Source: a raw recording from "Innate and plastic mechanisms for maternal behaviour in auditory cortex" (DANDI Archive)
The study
Virgin female mice can learn to retrieve isolated pups, which emit ultrasonic distress calls, while co-housed with a mother and litter. The authors imaged calcium in excitatory or inhibitory neurons of the auditory cortex of female mice during pure tones, recorded pup calls and altered calls. They ask how much of the cortex's sensitivity to calls is innate and how pup experience and oxytocin shape it.

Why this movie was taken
It is one of many recordings, a baseline from a pup-naive virgin female (C57BL/6) before co-housing; she was imaged again after retrieval began. Pure tones in half-octave steps were played, but sound times are not stored. In vivo two-photon imaging shows a calcium indicator (type not recorded) in inhibitory neurons; a cell brightens as calcium rises with firing. One grey panel; scale not recorded. The excerpt covers raw frames 206-439 of 1450, at about 3.9 frames per second, 0 to 59.14 s on the clip's clock. A centred running mean of 3 frames (0.8 s) and slight smoothing blur fast changes; contrast is fixed, gamma 0.85, enlarged 1.5-fold. Motion and bleaching are uncorrected, and the picture may be rotated or mirrored. It was not chosen for its content and may be uneventful.

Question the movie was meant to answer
How, if at all, does the activity of inhibitory neurons in a pup-naive female's auditory cortex vary while tones of different frequency are played?

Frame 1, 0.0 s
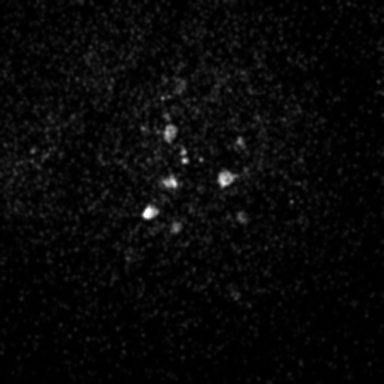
These are inhibitory neurons in the auditory cortex of an awake or anaesthetised (not stated) pup-naive female mouse, a sparse minority among excitatory cells that carry no label here. In other work, cortical interneurons receive tone-driven excitation from thalamus and neighbouring pyramidal cells and release GABA back onto them, shaping how strongly, how briefly and to which frequencies the circuit responds. Parvalbumin, somatostatin and VIP classes differ in tuning, but this label does not separate them. When an interneuron fires, calcium enters through voltage-gated channels and its indicator brightens, then fades over perhaps a second as calcium is cleared. The tones test which cells follow which frequencies before any pup experience.

About eight somata stand out. The cell with a short process keeps a darker centre, as expected when the indicator is excluded from the nucleus, which suggests a healthy cell. The compact cell at the cluster's edge is brightest and looks filled, from high calcium, heavy expression or an optical section missing its nucleus. Small spots between the somata are probably dendrites cut in cross-section. One frame cannot separate resting calcium from firing, so this is the baseline against which each cell's later changes should be judged.

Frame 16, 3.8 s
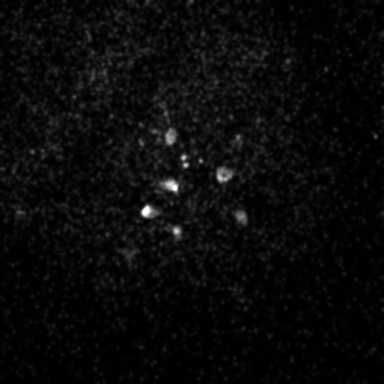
Two interneurons, the elongated soma between the compact bright cell and the paired spots and the ring-shaped cell, brighten together and peak at about 2.6 s, each by roughly half from its low near 1 s, while the upper soma hardly changes. Shared excitation could make both fire more and raise their calcium through voltage-gated channels. The elongated soma is still fairly bright at 3.8 s, whereas the ring-shaped cell has fallen back by then.

From about 3.1 s the diffuse signal of the labelled neuropil, the mesh of neurites between and beyond the somata, also begins to rise, and the small lower soma brightens with it. A rise spread over so much tissue suggests many interneuron processes gaining calcium at once, but without tone times it cannot yet be called a response to sound.

Movement in depth is a partial alternative for single cells. The upper soma gradually reveals a thin process, probably a dendrite, from about 2 s, and the ring-shaped cell loses its short process and shows its dark nucleus more clearly. Sideways movement is small, well under a tenth of the field's cell cluster, so any change of section must be mainly in depth.

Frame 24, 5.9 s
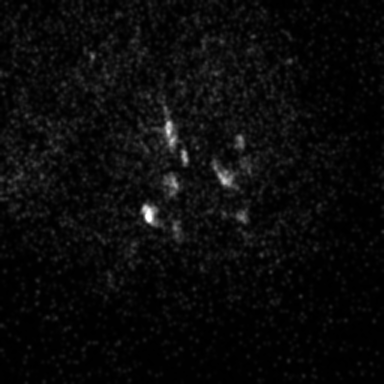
The labelled neuropil completes a brief rise that peaks at about 4.1 s, by about a sixth of its earlier brightness, and falls by 5 s, as expected if many interneuron processes gained calcium together and then cleared it. It spreads well beyond the somata, so a shift of one cell through the optical section does not explain it. A tone could drive it, but one such rise cannot show that.

The somata are harder to read, because the section is probably changing depth. Between 4.6 and 5.6 s the upper interneuron brightens while a second, sideways process appears at its soma and its first process becomes clearer, as expected when the section reaches the level where dendrites leave the cell. Over the same period the ring-shaped cell loses its dark nucleus. The paired spots join into a short rod while the compact bright cell stays compact, so they are probably one dendrite rather than two separate cross-sections, as first suggested.

The small lower soma peaks near 4.6 s, then fades along with the elongated soma as these shapes change; falling calcium could contribute. By 5.9 s several cells are stretched along a similar direction, fitting faster tissue movement blurred by the frame averaging.

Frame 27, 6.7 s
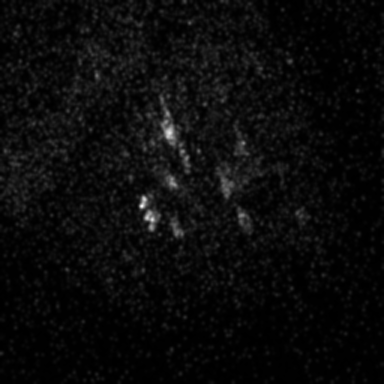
The brain is still moving, probably more abruptly, so no interneuron shows a calcium rise that can be separated from displacement. From 6.1 s the compact bright cell appears as two bodies. The smaller is absent at 5.9 s and holds its place through 6.7 s, as a single displaced frame would within the three-frame average, so this is more likely one cell shown twice than a second cell lighting up. Its dimming at 6.7 s likewise need not mean falling calcium.

The depth of the section probably changes too. A soma with a darker, nucleus-like centre replaces the small spot at the cluster's lower far side, and a faint cell emerges beyond it as the elongated soma dims.

The rod below the upper soma becomes a beaded row about as long as the compact cell's split, so calling it a dendrite was too confident. A body movement could cause such a jolt, and in other work movement itself alters interneuron firing, which would be hidden here.

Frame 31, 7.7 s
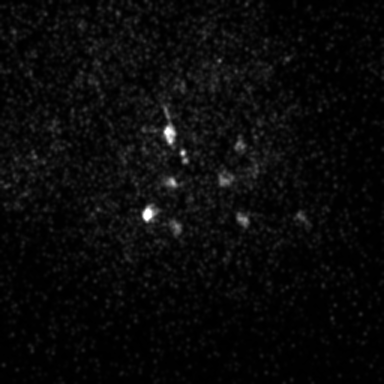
The tissue is settling after the jolt, and the interneurons regain compact shapes together, so their brightening is better explained by the brain coming to rest than by a burst of firing. The compact bright cell is a single body again by 6.9 s and brightest from 7.2 s, which supports the view that its split was one displaced cell. The upper soma sharpens over the same period, its signal no longer smeared along the direction of movement.

The beaded row shortens and separates into two spots by 7.7 s, so the rod was probably a motion smear; the pair again fits cross-sections of neurites, or swellings along one.

The section may not have returned to exactly its earlier depth: the faint far cell remains visible, and the upper soma's sideways process faintly reappears at 7.7 s. Calcium could have risen in the two brightest cells during the jolt, but only changes that continue once the tissue is still would show it.

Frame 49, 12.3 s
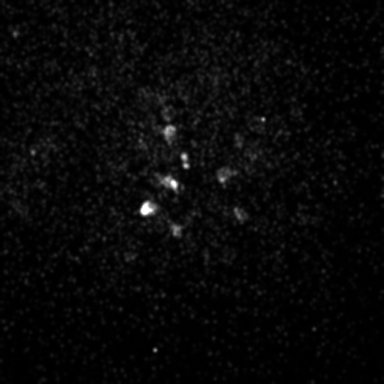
The labelled neuropil rises briefly again, from about 8 s to a peak at 9.0 s, by about a sixth, and sinks over the next second or so. The small lower soma and the dim soma beyond the compact cell brighten over much the same time. This is about 5 s after the first such rise, so many interneuron processes may be gaining calcium to the same repeated input, perhaps a tone, although two events cannot establish a rhythm.

The tissue is also settling in depth after the jolt, and this fits the slower, opposite changes better. The upper soma dims, mostly by about 10 s, and its process, traceable furthest at 8.4 s, shortens until it is lost by 12.3 s. Meanwhile the elongated soma brightens, mostly after 9.2 s. This roughly reverses the exchange seen between 3.8 and 5.6 s, as expected if the section is returning towards its earlier depth, and the faint far cell fades over the same seconds.

Falling calcium could contribute to the upper cell's dimming, and firing to the elongated cell's brightening. However, the latter's strongest signal is a small spot on one edge, which could equally be a newly sectioned part of the cell or an adjoining neurite.

The compact bright cell stays bright well after the jolt, so its brightness is not a brief calcium transient caused by it.

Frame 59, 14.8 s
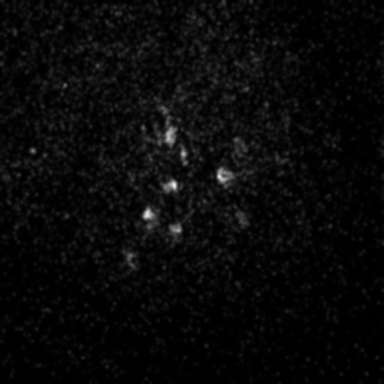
The ring-shaped interneuron probably gains calcium together with the surrounding neuropil. Its signal more than doubles between 13.5 and 14.8 s, mainly in the cytoplasm around a dark nucleus, while the diffuse neuropil signal rises by about a seventh to a peak near 14.5 s. The small lower soma and a dim soma beyond the compact cell brighten over the same second. A shared input that makes several interneurons and their neurites fire would do this.

This is the third neuropil rise, after those at 4.1 and 9.0 s, so they are about 5 s apart. Such spacing would suit tones delivered at regular intervals, although the sound times are unknown.

Not every cell joins in. The compact cell falls by about half from 13.6 s, gaining a fainter lower part, and the upper soma lengthens and regains its process without much change in total signal. Between the somata, a third small spot comes and goes near the pair, which becomes a thin streak, as expected if neurites cross the section differently. The section therefore probably changes depth as well, and the ring-shaped cell's faint outward process could partly reflect that.

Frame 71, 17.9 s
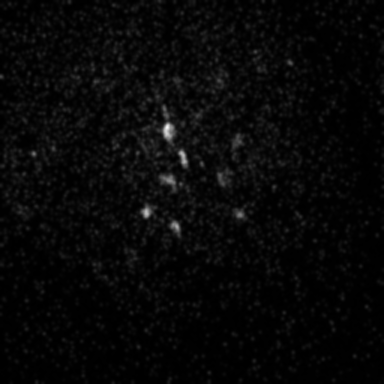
The ring-shaped interneuron probably clears calcium after its rise. Its signal peaks near 15.1 s, then falls to about a third by 17.4 s, with most of the drop within about 1.5 s, a plausible speed for calcium being pumped out. Its outline and dark nucleus remain visible while it dims to 16.4 s, meeting the test set at 14.8 s; only afterwards does it shrink to a faint patch. The neuropil sinks over the same period, so cell and neuropil rise and fall together.

The other somata fit this less well. The compact cell and elongated soma dim from about 16.4 s, while the upper soma brightens from 16.9 s, gaining a slightly darker centre and keeping its process, as expected if the brain revisits a similar depth to that before 5.6 s. The upper soma's rise comes when the neuropil is quiet, so firing of its own is possible, but no shared drive is evident.

The paired spots join again while the upper soma stays well defined, so dismissing the rod as motion smear was too strong; a neurite lying partly within the section is again plausible.

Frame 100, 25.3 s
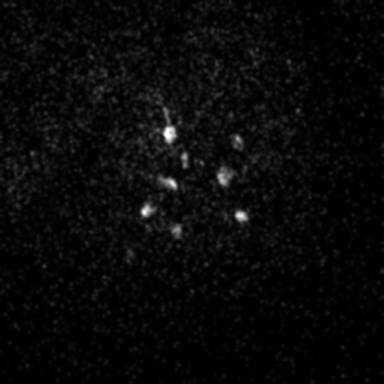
The ring-shaped interneuron probably fires again, as part of a shared event. The neuropil brightens from 18.4 s to a peak at 19.5 s, by about a fifth, and the ring-shaped cell follows, more than tripling by 20.3 s and falling back by 22.8 s. Its ring outline and dark nucleus persist through most of the rise, to 20.2 s, which favours calcium over a new slice; the cytoplasm then fills and a tapered outward process appears, so calcium entering that neurite or some shift in depth may add to it.

A weaker neuropil rise follows at about 24.6 s. The upper soma nearly doubles, and the compact and small lower somata and the soma level with the upper cell start to brighten, all from about 23.6 s. The rises at 4.1, 9.0, 14.5, 19.5 and 24.6 s keep a spacing of about 5.1 s. Another mouse's tone recording shows the same spacing, so they are probably driven by tones. Different cells dominate successive events, which could reflect different frequencies or trial-to-trial variation.

The soma across the cluster from the compact cell behaves differently, climbing about threefold over some 4 s from 20 s without following each event. At 20.5 s a thin link runs from the upper soma towards the paired spots, so they probably lie on one of its dendrites.

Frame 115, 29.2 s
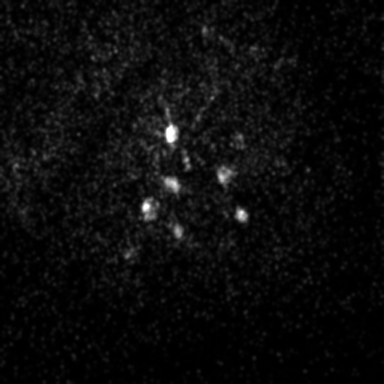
The neuropil begins its next rise at about 28.5 s and is already about a quarter brighter by 29.2 s, on the same roughly 5 s rhythm and stronger than any before. The compact interneuron doubles and the upper soma brightens over the same half-second, and thin neurites become visible in the neuropil beyond the upper soma. A shared drive, probably a tone, raising calcium in somata and neurites together explains this better than a shift in depth alone. The tissue does step slightly sideways just beforehand, at about 28.7 s, so a movement, perhaps one evoked by sound, may accompany it.

Earlier, the ring-shaped cell shows a transient of its own: it nearly doubles between 25.1 and 26.4 s and returns by about 27.9 s while the neuropil is steady. Its dark nucleus is visible near the peak, so firing is plausible, but it does not belong to the shared event. The nucleus then disappears and returns by 28.7 s, which suggests that the section also wanders.

The compact cell's small rise at 25.3 s fades over about 2 s, a plausible clearance of calcium. The soma across the cluster stays bright for most of the interval, so its earlier brightening was not a brief transient, but it dims in the last half-second as the others rise.

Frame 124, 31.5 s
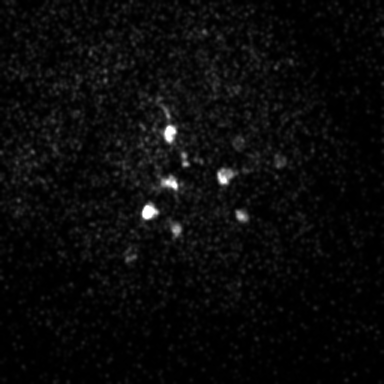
Several interneurons and their neurites fire or gain calcium together, and the compact cell does so most. Its total signal doubles again between 29.2 and 29.7 s, reaching nearly four times its level at 28.7 s, as its dim lower half fills. The neuropil peaks at about 29.5 s and the small lower soma peaks with the compact cell, while the ring-shaped cell climbs until about 30.5 s. A burst opening voltage-gated calcium channels could produce a rise this fast. The event is spread through the tissue and falls on the roughly 5 s rhythm, so a tone probably triggers it, although tone times are not known.

Calcium is then probably cleared. The compact cell looks equally bright to 31.5 s because the display is saturated, but its total signal above the earlier baseline falls by more than a third between 29.7 and 31.2 s. The neuropil loses most of its rise by 30.7 s, and the neurites beyond the upper soma fade with it, so their fading need not mean a new section.

A depth shift may still contribute: a faint process from the compact cell appears by 30.0 s, the ring-shaped cell regains its outward process and then shows a darker nucleus, and a faint ring-like soma emerges beyond it by 31.5 s. The upper soma stays bright throughout.

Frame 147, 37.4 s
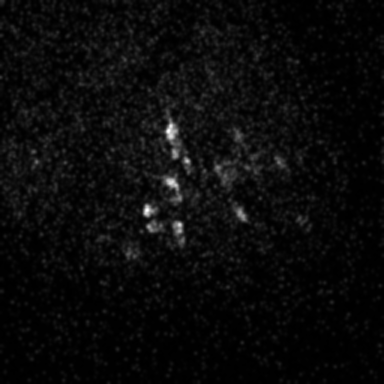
The neuropil and several interneurons brighten together again, about 5 s after the event at 29.5 s, before the brain jolts. From about 33.7 s the neuropil rises by a fifth to a peak at 34.7 s, and the ring-shaped, upper and small lower somata rise with it, the ring-shaped cell by about two-thirds. Shared input, probably a tone, is the simplest reason. The compact cell, which dominated the previous event, does not join; it goes on fading, to about half its 31.5 s signal by 35.3 s. Slow calcium clearance after strong firing fits this, although its bright area also narrows. Such differences between events could reflect tone frequency or variable responses, which cannot be told apart here.

The ring-shaped cell then falls from 35.3 s onwards, and the faint ring-like soma beyond it is brightest at about 36 s. The elongated soma climbs gradually to about 36.4 s without following the shared event.

At 37.4 s a new jolt begins: the upper, compact, elongated and small lower somata each gain a second, dimmer body offset in much the same direction, while the ring-shaped cell smears into a faint patch. Separate cells would not light up at matching offsets, so these are the same cells caught in two positions within the frame average, and their dimming need not mean falling calcium.

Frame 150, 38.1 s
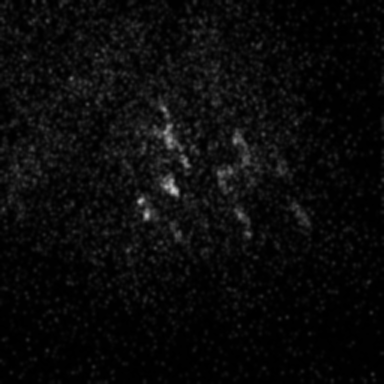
The brain is still in the jolt and probably swings back past its resting position, so the interneurons' general dimming is better explained by displacement than by falling calcium. The compact cell, doubled at 37.4 s, appears as three spots in a row at 37.6 s. The newest lies on the opposite side from the first displaced copy, which is gone by 38.1 s. One soma caught in successive positions by the three-frame average would do this; three separate cells switching on and off in such order is unlikely.

The upper soma stretches and dims by 37.9 s, and the small lower soma is reduced to a faint streak, with its signal spread along the movement or lost from the section. At 38.1 s the elongated soma regains a single, brighter body, and the ring-shaped cell shows a partial rim, so both may be starting to settle. Faint streaks beyond the ring-shaped cell become clearer, probably out-of-plane cells brought into the section. No tone response can be separated from this.

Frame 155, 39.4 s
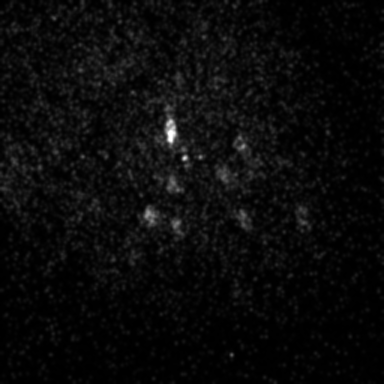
The brain is probably coming to rest after the jolt, but at a different depth, and this explains the interneurons' opposite changes better than a tone response. The compact cell still appears as two bodies at 39.2 s and becomes a single, broader and dimmer soma by 39.4 s, while the small lower soma regains a rounded shape. The streak below the upper soma breaks into separate spots, again fitting neurites crossing the section.

The upper soma shortens from its stretched form and brightens sharply between 38.7 and 38.9 s, staying bright to 39.4 s. Signal gathered back from the smear accounts for some of this, and a new slice or a calcium rise from firing during the jolt could add to it. The elongated soma meanwhile narrows and then fades to a faint patch, so its brightness at 38.1 s was not a sign of settling. This repeats the exchange between these two cells at 3.8 to 5.6 s, favouring a depth shift. A fade of the upper soma with its outline unchanged would support firing.

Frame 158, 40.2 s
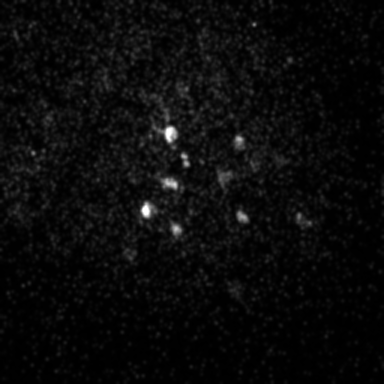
The brain is settling now, and this probably explains much of the joint brightening of several interneurons, but a shared burst of firing may be added to it. The upper, compact and small lower somata become rounder or more compact as their signal gathers from the smear, much as after the first jolt at 7.7 s. Their rises also fall where the roughly 5 s rhythm of neuropil events would place the next one, near 39.7 s. The neuropil is already bright from the jolt, however, and adds little, so sound-driven calcium cannot be separated from settling here. The compact cell brightens most, mainly from 39.7 to 39.9 s, but on one side only, with a dim part beside it, so the section also seems to cut it differently.

Depth is still changing too: the upper soma regains its sideways process by 39.9 s, the third spot near the pair fades, and a soma level with the upper cell loses its dark centre. The upper soma stays bright while the elongated soma recovers, so their exchange was not fixed, and the fade that would favour firing has not come. Movement-related firing could add to these rises; a decay with steady outlines would reveal it.

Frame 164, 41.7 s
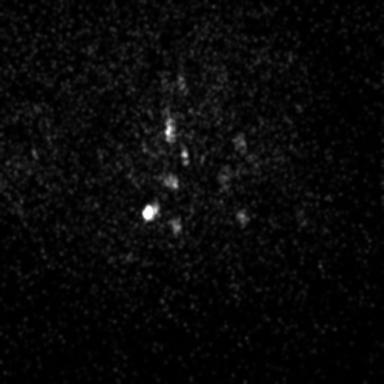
The compact interneuron is the best firing candidate of this stretch, because it brightens while its neighbours hold or fade. Between 40.2 and 41.0 s its dim side fills until most of the soma is bright, a speed that a burst opening voltage-gated calcium channels could produce. But a thin process, probably a neurite, emerges from it by 41.2 s, so a fuller slice through the cell explains at least part of the rise. It stays bright to 41.7 s, so there is still no decay to test the calcium reading.

The section is slipping in depth elsewhere too: the soma farthest across the cluster fades almost away. From 40.5 to 41.0 s the upper soma tapers towards the spots, now three beads in line, which supports their lying on one of its dendrites; the taper then withdraws.

By 41.7 s the upper and small lower somata lengthen and dim along a similar direction, so another movement is probably starting and their dimming need not mean falling calcium.

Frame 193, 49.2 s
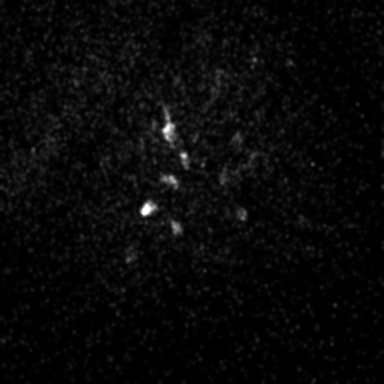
The neuropil stays quiet near 44.6 s, where the roughly 5 s rhythm of earlier events would place the next rise. If tones drive those events, this one perhaps had a frequency or level these interneurons follow weakly, or the response simply varied. The next rise is only beginning as the interval ends, at about 49 s, and the compact cell rises with it, by more than half between 48.4 and 49.2 s.

Before that, the compact cell is fullest at 43.0 s, then fades until 48.4 s to less than half. That is the decay awaited at 41.7 s, but it takes about 5 s and the soma narrows, with a darker off-centre patch at 45.6 s that could be its nucleus. Calcium clearing after sustained firing may contribute, and a changing slice may account for part of it.

The upper soma rounds up by 43.0 s, so the movement suspected at 41.7 s was brief. It brightens between 45.6 and 47.9 s as its process returns, and the small lower soma also brightens, peaking near 47 s. These rises fall off the rhythm and accompany a small sideways shift, so displacement or spontaneous firing fits them better than a tone. Meanwhile the faint cell beyond the upper soma disappears, and a dim soma emerges beyond the compact cell, as at 14.8 s.

By 49.2 s the upper soma's process is longer while its body dims, and its opposite end tapers towards the paired spots, again fitting a shared dendrite.

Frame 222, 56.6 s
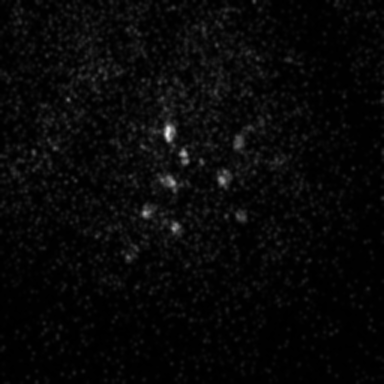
The neuropil brightens by about a quarter twice more, peaking at 50.2 and 55.3 s, 5.1 s apart, and different interneurons join each time. In the first event the compact cell, the ring-shaped cell and the dim soma beyond the compact cell rise together. In the second, the upper and ring-shaped somata rise modestly, while the compact cell stays dim. Regular tones are the likeliest drive, and different frequencies could recruit different cells, but response variability would look the same without tone identities.

After the first event the compact cell probably clears calcium. It is fullest around 50.2 s, still bright at 51.7 s, then fades to about a third of its peak by 54.0 s, while the upper, elongated and small lower somata change less. At 54.0 s it also looks narrow, as a shifted section would make it, but by 55.3 s its broad outline has returned and it remains dim, which a slice effect alone does not easily explain. The fade is selective, which argues against bleaching across the field.

The section does still wander. The ring-shaped cell shows its dark nucleus at 52.7 and 55.3 s, and the upper soma's process shortens, lengthens again and is nearly lost by 56.6 s.

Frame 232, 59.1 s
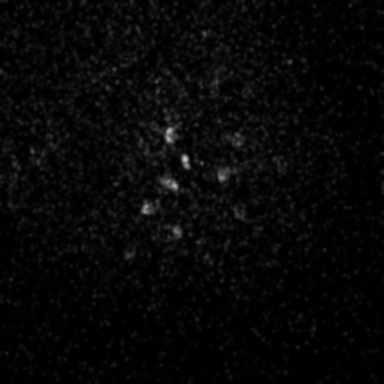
The section probably keeps drifting in depth, and no interneuron shows a clear tone response as the excerpt ends. The upper soma dims into a bright rim around a darker centre by 57.3 s while its process returns, longest around 57.9 s and lost again by 59.1 s. The ring-shaped cell shows its nucleus at 57.9 s, then an outward process at 58.6 s. The elongated soma fades by 57.9 s and recovers by 59.1 s, as a passing shift would allow.

One of the paired spots brightens sharply at 57.9 s, then merges with its partner into a rod. Local dendritic calcium is possible, but the upper soma, its likely parent, does not brighten with it, so a better-centred slice through the neurite is at least as likely.

The compact cell remains well below its 50.4 s brightness despite a broad outline, modestly supporting the earlier case for calcium clearing after firing. Testing frequency tuning here would need tone times and depth-stable imaging.

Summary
These auditory-cortex interneurons probably respond together, modestly and repeatedly, to sound. The labelled neuropil between and beyond the somata brightens for a second or two, by about 7 to 26%, at about 4.1, 9.0, 14.5, 19.5, 24.6, 29.5, 34.7, 50.2 and 55.3 s. The events keep a spacing of 5.1 s; one expected near 44.6 s is absent and one near 39.7 s is hidden by movement. In other work such cells are driven by thalamus and pyramidal neurons and return GABA; neither that input nor that output is visible here.

Individual somata join different events. The ring-shaped cell rises at 13.5 to 15 s, more than triples by 20.3 s and rises again near 34.7 s. The compact cell reaches nearly four times its earlier signal at 29.7 s, then fades over about 5 s; its early decay is masked by display saturation. It rises again from about 39.5 to 41 s and at 48.4 to 50.2 s, then fades by 54.0 s.

Abrupt movements at about 6 to 7 s and 37 to 39 s doubled or smeared several somata. Otherwise sideways movement was mostly within a tenth or so of a soma's width, but changing nuclei and processes show that the section also wandered in depth.

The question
The movie gives good evidence that inhibitory activity varies while tones are played, but cannot say how it depends on frequency, because tone identities and times are not stored. The neuropil events recur every 20 raw frames. Another mouse's tone recording has the same best period and nearly the same position in the frame count, and so does a third mouse's recording with pitch-shifted calls; two other call recordings show no clear rhythm. Stimulus trials are therefore the likeliest cause, although this is an inference. Sideways movement did not follow the rhythm, and soma shapes did not change clearly more at these times than at others, so movement is an unlikely sole cause. However, pure tones can trigger small whole-body twitches in mice [PMC13326863], and depth movement was not measured directly.

Event size differed, from strong at 29.5 s to absent near 44.6 s, and so did the cells that joined. This could reflect tuning, level or trial-to-trial variation. Some changes did not follow the rhythm, such as the ring-shaped cell's transient at 26.4 s and the slow threefold climb of the soma across the cluster from 20 to 24 s; these may be spontaneous activity or shifts in depth. Opposite changes, as at 3.8 to 5.6 s, mostly accompanied altered cell profiles and do not show different tuning.

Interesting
1. The neuropil follows the 5.1 s rhythm more reliably than any bright soma, perhaps because it averages neurites of many interneurons with different preferences. Confidence is high for the rhythm, moderate that sound causes it. Tone times, silent trials and depth-corrected imaging would test it.

2. The compact interneuron rises within a second and fades over several, perhaps reflecting sustained firing or slow calcium clearance. It dominates the events at 29.5 and 50.2 s but not those at 34.7 and 55.3 s, as a frequency-tuned cell might. Confidence is low to moderate, because its section changes too. Sorting trials by tone, with a calcium-insensitive second fluorophore and cell-attached recording, would separate these causes.

3. The paired spots and upper soma can change differently: at 29.2 s the soma is bright and the spots faint, whereas at 57.9 s one spot brightens without the soma. This could be local dendritic calcium, if both belong to one cell. Confidence is low, as depth drift could do the same. Tracing the neurite in a stack and imaging soma and dendrite together rapidly would test it.

